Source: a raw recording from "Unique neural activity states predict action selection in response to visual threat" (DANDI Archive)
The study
The authors repeatedly show behaving adult Drosophila a looming visual object, a model of an approaching threat, while recording calcium signals across the brain by volumetric two-photon imaging. They ask how a visual threat affects activity across the brain and how brain state relates to the action the fly then takes.

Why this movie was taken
It is one of a collection of such recordings from different flies, not chosen for what it shows, and may be uneventful. The fly is 5 days old, sex not recorded. GCaMP6f brightens with neural calcium. The view is the central brain with the optic lobes at either side; orientation may be rotated or mirrored. Left: fluorescence at fixed contrast. Right: change from the clip mean, orange up, blue down, -15% to +15%, smoothed over 23 µm. This is a continuous excerpt, not a trial average: 160 volumes over 84.57 s, about 1.88 per second (inferred rate). Pixels are 1.31 µm, enlarged from 7.8 µm sampling. Thirty planes (150 µm depth) are averaged and smoothed in time, so regions but not single cells are resolved. Stimulus times could not be aligned, and the fly's movements are not shown. Motion and bleaching are uncorrected: paired orange and blue edges can be brain movement, faint mottling is photon noise, and an even change outside the brain is probably stray screen light.

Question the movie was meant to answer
Does fluorescence change during this period, where and when, and could any change be movement or artefact?

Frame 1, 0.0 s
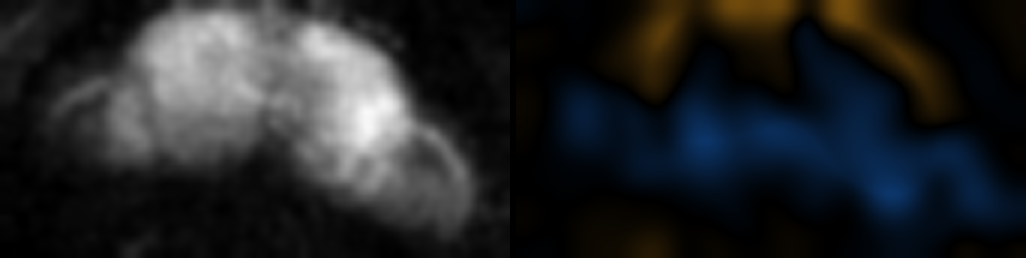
The brain of this behaving fly is a continuous mass of neuropil, where axons and dendrites meet. The two bright halves of the central brain flank a dimmer midline, and an optic lobe lies at each side, its curved band probably a layer of synapses seen edge-on. GCaMP6f brightens when spikes or synaptic input let calcium into neurons, so each region here reports the pooled activity of many cells. In other work, optic lobe neurons such as LC4 and LPLC2 detect looming and pass it to central brain glomeruli, where descending neurons, including the giant fibre, can trigger takeoff or other actions. Walking and arousal also raise calcium across much of the fly brain, so the experiment asks how threat signals and brain state combine.

At the start, much of the central brain and both optic lobes sit modestly below their clip average, which could mean a quieter state than later. However, one outer margin of the brain is above average, right beside the lowered interior. That pairing fits a brain lying slightly toward that margin, so displacement probably explains part of the pattern. Baseline brightness differences between regions may reflect indicator expression or depth as much as activity, and one frame cannot show a response.

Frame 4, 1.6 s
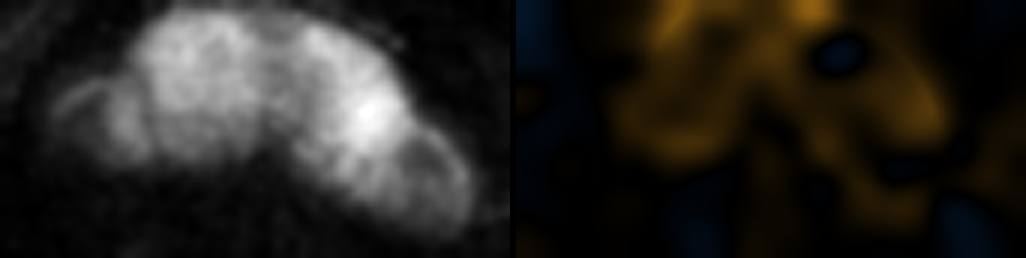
Neurons across both halves of the central brain probably became more active together. Their pooled GCaMP6f signal climbs slowly from below the clip average during the first second, then crosses to a few percent above it between 1.1 and 1.6 s. The optic lobes change less: both lose their initial deficit, but parts stay near or slightly below average.

The raised outer margin persists while the interior beside it brightens, so the brain sliding back sideways would not easily explain the rise. A shift in depth could still brighten both halves. The initial displacement reading therefore still fits the margin, but the interior deficit may have been partly real low activity.

Such a broad, bilateral rise resembles the brain-wide calcium increase that accompanies walking or arousal in other work, where neuromodulators and movement-related signals reach many regions. A looming response could also recruit the central brain, but without stimulus times or behaviour the trigger remains unknown.

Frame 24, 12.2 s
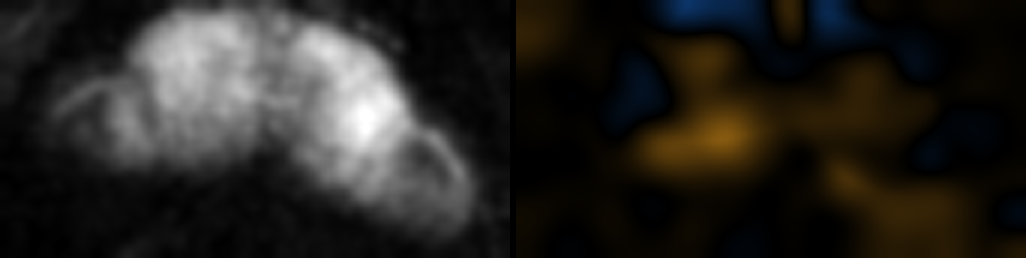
The central brain completes its shared rise, loses it, and then makes a second one. GCaMP6f reaches about 3% above average through nearly all of both halves at 2.1 to 2.7 s and falls back to about average in the interior by 4.3 s, while the convex rim stays bright. It climbs again by about 3% through both halves at 11.2 s. The brain moves by about 2 µm in this time. That accounts for much of the rim, which dims by 12.2 s as the brain moves away from its convex side, but it should change the interior by less than 1%. The two shared rises therefore probably include real pooled activity, perhaps with walking or arousal, though a depth shift remains possible.

Both optic lobes rise by 4 to 5% at 10.1 to 10.6 s, about half a second to a second before the central halves peak. Visual input or a brain-wide arousal signal could give that order, but volumes are only half a second apart and stimulus times are unknown, so no looming signal can be identified.

A small patch in the midline's convex notch follows its own course, from about 18% below average at 8.0 s to 24% above at 11.2 s, and is back near average by 12.8 s. Sideways movement should change it by only a few percent. Neurons there may have fired together, or other tissue may have moved in from a different depth.

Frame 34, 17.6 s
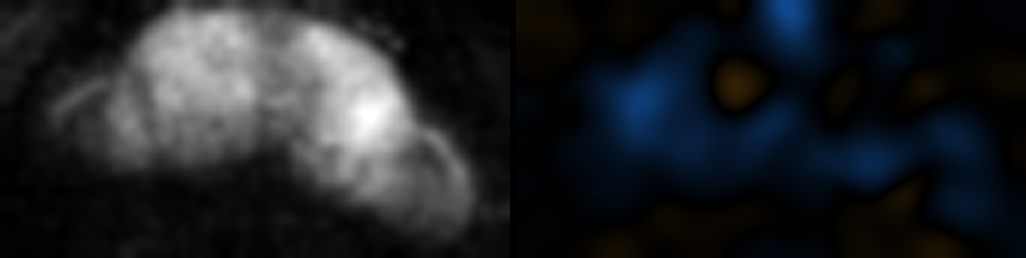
The central brain loses its raised signal, and both halves settle a few percent below the clip average. GCaMP6f stays up through the interior until 13.8 s, fades by 14.9 s, then drops below average by 16.0 s, first around the midline and in one half with its neighbouring optic lobe. By 17.0 to 17.6 s the deficit is strongest in the opposite optic lobe, where the inner part next to the central brain is about 7% low, while a small patch near the midline stays above average.

Pooled activity may be falling as an earlier active state ends. GCaMP6f clears fast enough to follow a decline over one to two seconds. The brain moves about 2 µm back toward its convex margin between 12.8 and 16.5 s, but movement of that size should change the interior and this part of the optic lobe by less than 1%. A depth shift could still dim them. No focal optic lobe rise precedes the drop, so nothing points to a looming response.

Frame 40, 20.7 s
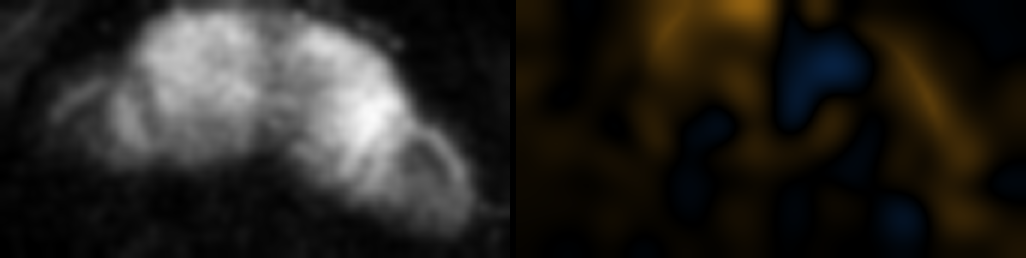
The central brain and both optic lobes recover from the dip within about two seconds. GCaMP6f first rises around the midline at 18.1 to 18.6 s, then along a band through the half with the lateral bright focus toward its optic lobe by 19.1 s. The other half crosses above average only at 19.7 s and brightens most near its convex margin from 20.2 s.

The optic lobe beside the bright-focus half makes the largest swing, from about 4% low at 16.5 s to 5% high at 20.2 s, and peaks before either central half. The opposite optic lobe climbs from 7% low to about average by 19.1 s. A staggered spread could mean that different circuits regain activity at different times, perhaps with renewed movement, arousal or visual input.

The convex margin has a simpler explanation. The brain moves almost 2 µm back toward it between 19.1 and 20.7 s, so the narrow stripe along the outer flank is probably displacement. Without stimulus times or behaviour, the optic lobe rise cannot be assigned to looming.

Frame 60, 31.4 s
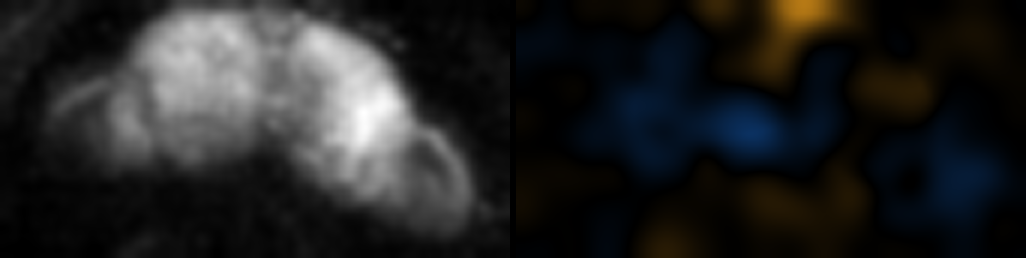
The central brain stays mildly bright for most of these ten seconds. GCaMP6f in the interior of both halves averages about 1 to 2% above the clip mean from 21 to 30 s, with a return to average near 24.5 s and a shared rise of about 2% through most of both halves at 28.2 s. Modestly raised pooled activity could explain this. A slow loss of baseline by bleaching would also make early values look a little high.

Movement shapes the rim. By 24.5 s the brain lies about 1.5 µm toward its convex margin, and a bright rim runs from the midline into the half with the lateral bright focus, while the other half's interior and both optic lobes are slightly low.

The midline's convex notch rises far more than that shift predicts, to about 30% above average at 23.4 s, and is back at average by 27 s. This repeats its rise at 11.2 s. A small group of midline neurons may be firing in bouts, or a depth movement may recur there. By 31.4 s the notch is rising again while parts of the interior and both optic lobes fall by up to about 4%. The optic lobes show no matched rise leading these changes, so nothing identifies a looming signal.

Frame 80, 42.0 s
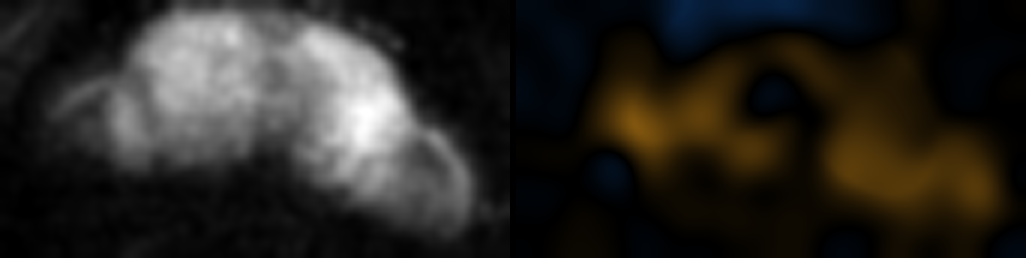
The central brain swings between low and raised GCaMP6f signal without settling. The midline notch peaks again at about 20% above average at 32.4 s while much of the interior and both optic lobes are low. By 34.6 s both halves are about 2% up and both optic lobes have risen, most strongly the inner part of the lobe beside the first half (the half without the lateral bright focus), which goes from 6% low to 8% high in about two seconds. The brain also moves about 1.5 µm away from its convex margin by 35.1 s. That explains the dim margin, which persists at 36.7 s, but should hardly change the interior or this optic lobe.

A second swing follows. At 40.4 s the interior of both halves is low, and by 42.0 s both halves recover by 3 to 5%. The first half's optic lobe turns upward from 39.9 s and is already 7% up at 41.5 s, roughly half a second before the central halves cross their midpoint.

Shared changes in neural activity, perhaps linked to arousal or movement, are therefore likely contributors, though a depth shift is not excluded. An optic lobe that starts first could be carrying visual input, but the lead is close to the half-second sampling and stimulus times are unknown, so a looming response remains possible rather than shown.

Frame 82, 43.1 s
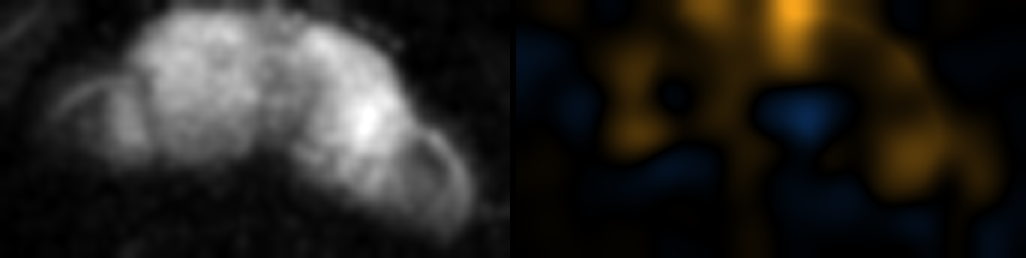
The central brain briefly extends its shared recovery, then begins to lose it. At 42.6 s GCaMP6f is 2 to 3% up through about nine tenths of both halves, and at 43.1 s most of the brain is still raised, strongest toward the optic lobes. The concave edge of the first half and a patch just inside the midline's convex edge fall below average.

The brain moves about 1.4 µm back toward its convex margin between 42.0 and 43.1 s, which fits the return of signal along that margin and the loss at the concave edge. The midline notch does more than this: it goes from 6% below average to 24% above within the same second, when the shift predicts a change of only a few percent. Neurons at the midline surface may be firing again as at 23.4 s, although a local depth movement could look the same.

The broad rise is not a displacement effect either, so it probably includes pooled activity related to arousal or movement. The first half's optic lobe is already declining from its peak, so there is no new looming-like rise.

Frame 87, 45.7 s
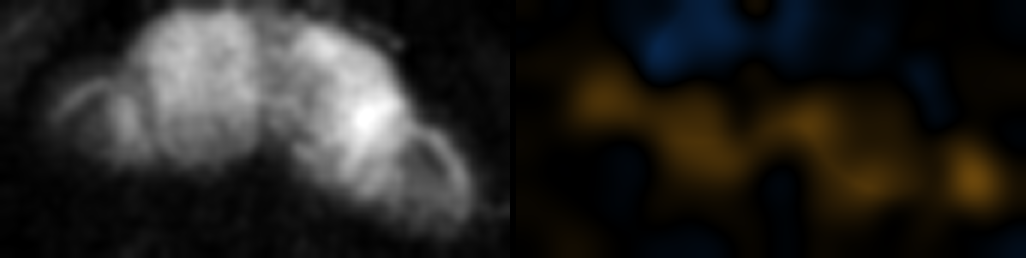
The central brain trades its convex-margin signal for a raised band through the interior as it rocks about 1.5 µm away from that margin. GCaMP6f in the midline notch stays high until 44.1 s, falls quickly by 44.7 s and is about average by 45.2 s, when the margins of the first half are also dimming. This reverses the shift seen at 43.1 s, though the notch falls by more than displacement should produce, so its own rise is probably ending.

The interior band is staggered. It strengthens at the border of the first half and its optic lobe by 44.1 to 44.7 s, reaching 6 to 7% there, then joins across the midline and reaches the opposite optic lobe, which is about 5% up at 45.7 s. A movement of this size should change these places by less than about 1%. Activity passing between optic lobes and central brain, driven by vision or arousal, is therefore a reasonable reading, with a depth shift the main alternative. The order alone does not identify a looming response.

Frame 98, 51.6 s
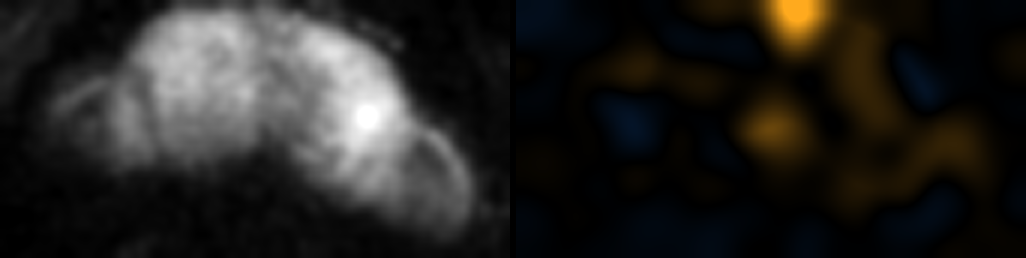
The central brain does not keep its raised interior band, which fades to a patchwork within about one second. A more localized rise then builds beside the midline in the second half, reaching about 5% at 49.5 to 50.0 s while the adjoining convex edge is low. The brain lies somewhat less than 1 µm away from its convex margin at that time, enough to dim the edge slightly but not to lift the interior. Much of this half is still a few percent up at 50.5 s, so local circuits were probably active there for a second or two, though a depth change remains possible.

By 51.6 s the rise has shrunk to a patch deeper beside the midline, while the midline's convex notch climbs from about average at 50.0 s to 24% above it. The brain is close to its usual position by then, so tissue sliding sideways into the notch does not explain the rise. It is the fifth such event in the same small place, each lasting about two seconds, which suggests recurring activity in a few midline cells or a recurring local movement in depth. The optic lobes show no matched or leading response, so looming-driven input remains unsupported.

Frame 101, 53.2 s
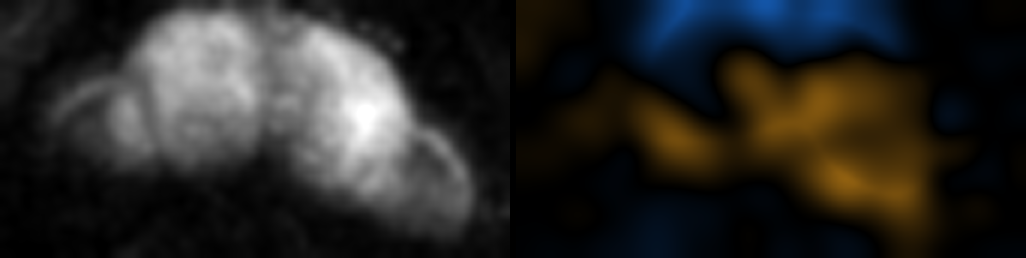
The second half of the central brain brightens as the whole brain rocks about 2 µm away from its convex margin. The midline notch is still high at 52.1 s and falls by 52.7 s, as in its earlier two-second events. By 53.2 s the margins of both halves are clearly below average and the second half is up toward its opposite, concave border. Loss on one edge with gain on the other is what displacement would produce.

The slide does not account for the interior. The patch deeper beside the midline and the concave border of the second half begin to strengthen at 52.1 s, before the brain has moved, and by 53.2 s most of that half's interior is about 4% up, when the shift predicts well under 1%. Neurons there may be more active, perhaps with movement or arousal, but tilt in depth could also favour this half, since the first half brightens mainly in a band toward its optic lobe. The second half's optic lobe loses most of its slight earlier rise, so looming-driven input remains unsupported.

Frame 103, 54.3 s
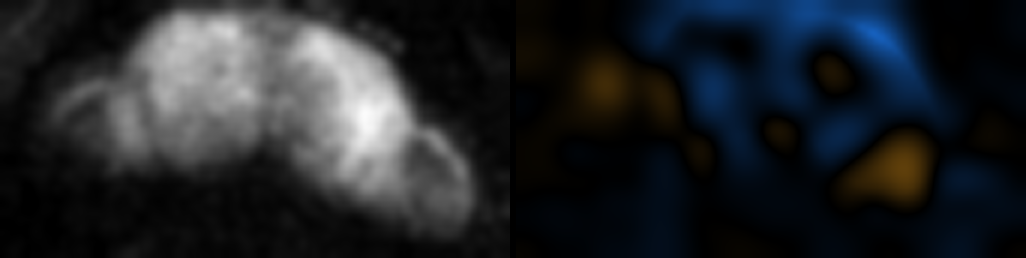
The central brain loses most of its raised GCaMP6f signal within about one second, and this time a simple slide back does not explain the loss. In the second half, the rise first thins through the lateral bright focus at 53.7 s, and by 54.3 s most of the interior has fallen slightly below average, leaving a patch at the concave border near its optic lobe. The convex margin stays low throughout, easing at the midline but remaining strongly reduced along the second half's flank, whereas movement back toward that margin should brighten it.

Neurons that were briefly more active may be falling quiet, since GCaMP6f can decay this fast. However, the dim zone on the second half's midline side now looks broader, so tilt or a depth change is at least as likely.

The first half's optic lobe rises a few percent near its border while the opposite lobe stays slightly low. This modest, one-sided change follows the central rise, so it does not support a looming signal driving that rise.

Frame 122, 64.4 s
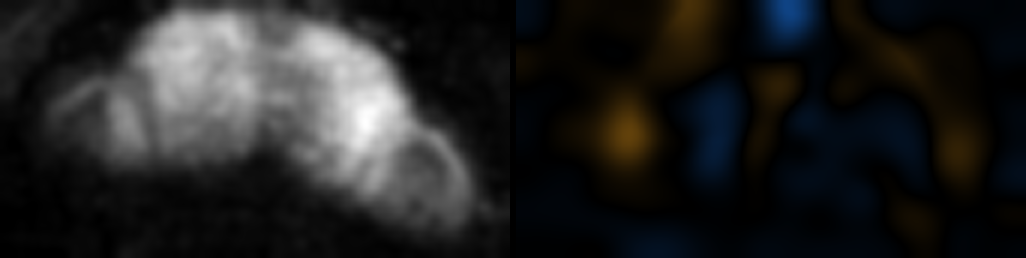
The central brain completes a broad dip and then loses any common direction. By 55.8 s GCaMP6f is about 3% below average through almost all of both halves, and the raised patch at the second half's concave border is gone. No bright rim matches this loss and displacement is under 1 µm, so sliding does not explain it; a brief drop in pooled activity or a depth shift are both possible. The dip lasts about two seconds: the first half's concave side is raised by 57.4 s, and by 58.0 s both halves average about 1% up.

Patches then rise and fade in different places, including the second half's border with its optic lobe at 59.6 s, as expected from small local activity mixed with noise and motion. The midline's convex notch sits about 10% low at 62.8 and 64.4 s, which is its usual level between events rather than a new loss.

Both optic lobes rise together by about 3 to 5% at 63.8 to 64.4 s, most visibly in the inner part of the lobe beside the first half, while the central halves stay at average. Displacement predicts almost no change there, so neural activity is likely. Visual input could do this, but with no stimulus times a looming response cannot be claimed.

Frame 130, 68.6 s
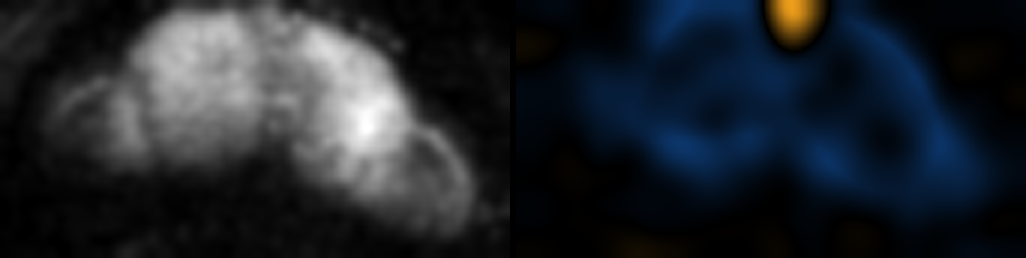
The central brain loses its scattered local rises and becomes broadly low. GCaMP6f patches fade by 64.9 s, and both halves are mildly low at 66.0 s. The convex margin then falls further while tissue near the concave midline rises at 67.0 s, as expected while the brain lies about 1.5 µm away from that margin.

That pairing breaks by 68.1 s as the brain returns. The concave rise is gone, and by 68.6 s nearly all of both halves is about 3% low and both optic lobes about 5%, with the brain almost back in position. A slide cannot dim opposite edges together, so a real fall in pooled activity, a depth change, or both are likelier. Bleaching is too slow to do this in two seconds.

The midline's convex notch does the opposite, rising from 67.0 s to 25% above average at 68.1 s while the flanks beside it fall. The flanks follow the displacement, but the notch does not: its earlier rises came with the brain on either side of its mean position. Local activity, or a depth movement confined to this gap, is more likely than sideways sliding. Neither optic lobe brightens, so looming remains unsupported.

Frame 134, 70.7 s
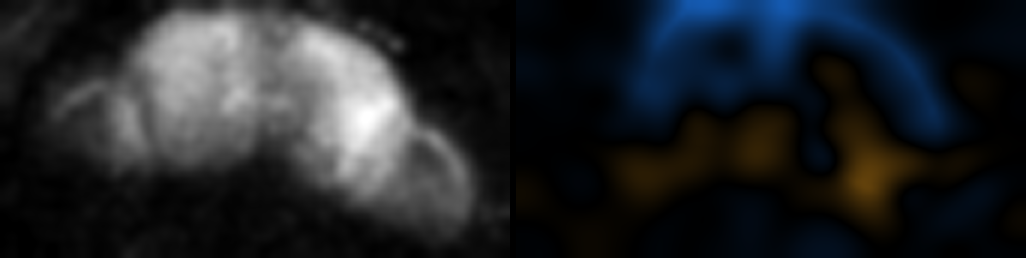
The central brain ends its broad dip by splitting into a low convex side and a raised concave side, probably because the tissue shifts about 2 µm away from the convex margin. GCaMP6f is lowest at 69.1 to 69.7 s, about 4% down in the first half and 3% in the second, while the signal in the midline notch steadily fades. By 70.2 s the notch rise has gone and the first half's convex flank has deepened. By 70.7 s the whole convex margin, notch included, is clearly below average, and a raised band runs along the concave side of both halves. Displacement fits this opposed pattern well.

It does not fit everything. The interior of both halves recovers by 3 to 4% within a second, and the strongest rise, about 6% beside the second half's concave border, is larger than a shift of this size should give. Neurons there could be recovering activity, with a depth change as the alternative. The optic lobes return toward average together with the central halves rather than ahead of them, so looming remains unsupported.

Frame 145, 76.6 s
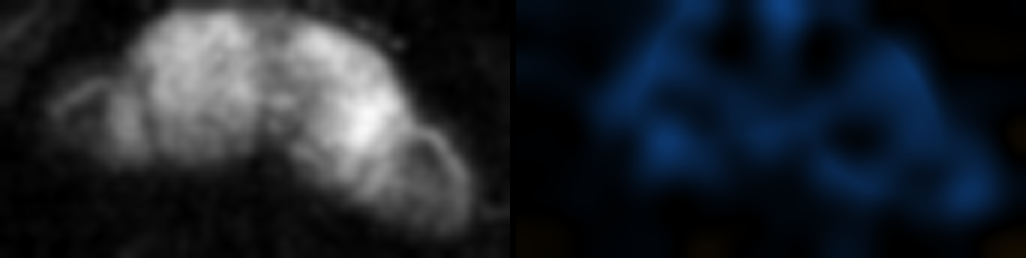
The central brain slips into another broad dip, with no raised edge to balance it. The split seen at 70.7 s weakens by 71.8 s and breaks into small patches as the tissue returns most of the way to its usual position. GCaMP6f then falls along the concave side of both halves by 75.5 s, and by 76.6 s the convex flanks, most of the interior and both optic lobes are a few percent low. Only small areas stay close to average, including one near the lateral bright focus.

As at 68.6 s, opposite edges dim together and the brain is hardly displaced, so sliding does not explain the dip. Pooled neural activity may have fallen, perhaps with reduced arousal, but a depth shift could do the same. Bleaching may lower late values, though not produce this drop within about two seconds.

The second half's optic lobe dims by about 5% at 72.9 s, recovers by 73.9 s, then falls again with the rest. A brief decrease on one side is not the local increase expected from looming detectors, so it gives no support for a looming response.

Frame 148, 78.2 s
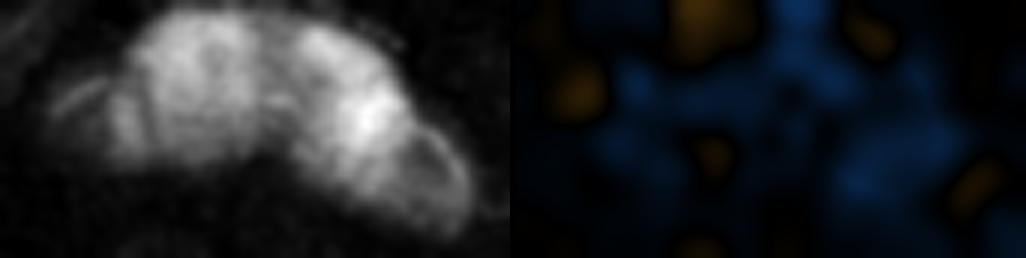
The central brain holds its broad dip for about one more second, then begins to recover unevenly. At 77.1 s the low GCaMP6f signal spreads through the midline and the second half's interior, including the lateral bright focus that had been spared, and both halves are 3 to 4% low. The deficit eases by 78.2 s: the first half's convex margin rises slightly above average, with a small rise on the second half's convex flank, while the midline notch and the second half's lateral, concave side stay low.

The brain has moved about half a micrometre toward its convex margin, which could lift the margins a little. A small patch at the first half's concave edge rises as well, so sliding alone fits poorly. Pooled activity may be recovering, but tilt or a depth shift could also give this asymmetry.

The first half's optic lobe brightens faintly at its outer end at 77.7 s, just before the convex margin. The rest of that lobe is still about 5% low and its signal recovers together with the central half, so this small patch is weak evidence for visual input and looming remains unsupported.

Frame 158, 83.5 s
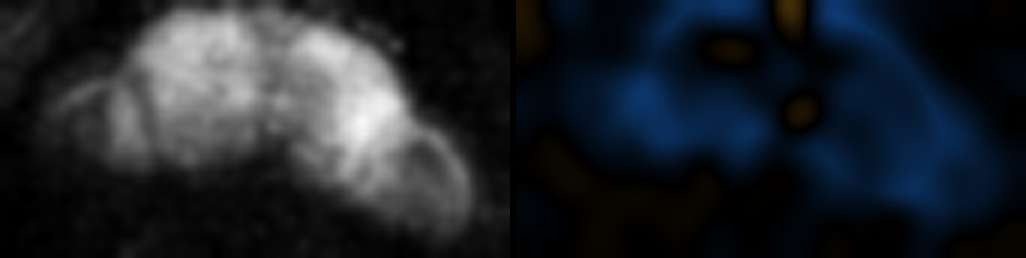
The central brain's recovery proves brief, and it sinks into another broad dip. GCaMP6f rises a few percent through the first half and along the second half's outer flank at 79.3 to 79.8 s, then breaks up by 80.8 s. By 83.5 s both halves, including their convex flanks, and both optic lobes are about 3 to 5% low, sparing small patches.

The midline's convex notch turns the opposite way. About 9% low at 79.8 s, it is 27% above average by 81.9 s, peaks near 30% at 82.4 s and is fading by 83.5 s, while the flanks beside it darken. The brain moves about 1 µm away from its convex margin by 83.0 s, which explains part of the dark flanks. It does not explain the notch, which begins to rise before this movement and by much more than a shift could give. As at 68.1 s, a burst of activity in a few midline cells or a depth movement confined to the gap are the likelier causes.

The interior dip is too broad for sliding and too fast for bleaching alone, so lower pooled activity or a depth shift remain open. Neither optic lobe brightens ahead of these changes, so a looming response remains unsupported.

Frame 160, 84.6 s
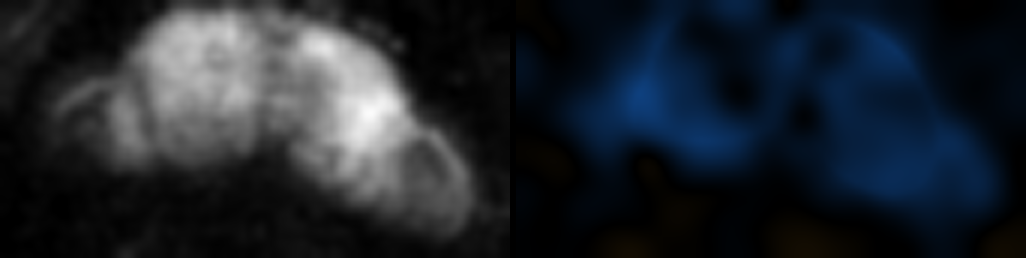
The central brain stays in its broad dip to the end of the clip, and the low state becomes more even. By 84.6 s GCaMP6f is about 3% down through nearly all of both halves and 5 to 7% down in both optic lobes. The deficit deepens along the first half's concave side at 84.0 s, then spreads up its lateral flank by 84.6 s, while the small spared patches inside that half and at the midline sink to about average or below.

The midline's convex notch loses most of its rise by 84.6 s, yet the dip persists, as it did after 68.1 s, so the two probably have different causes. Lower pooled activity, perhaps in a less aroused fly, is possible, and a remaining depth shift is not excluded. The brain is nearly in its mean position, so sliding is not the cause. A slow decline of about 2% per minute across the clip, probably bleaching or drift, could supply about 1% of the final deficit.

Neither optic lobe brightens, so the excerpt ends with repeated fluctuations, part movement and part possibly neural, and no identifiable looming response.

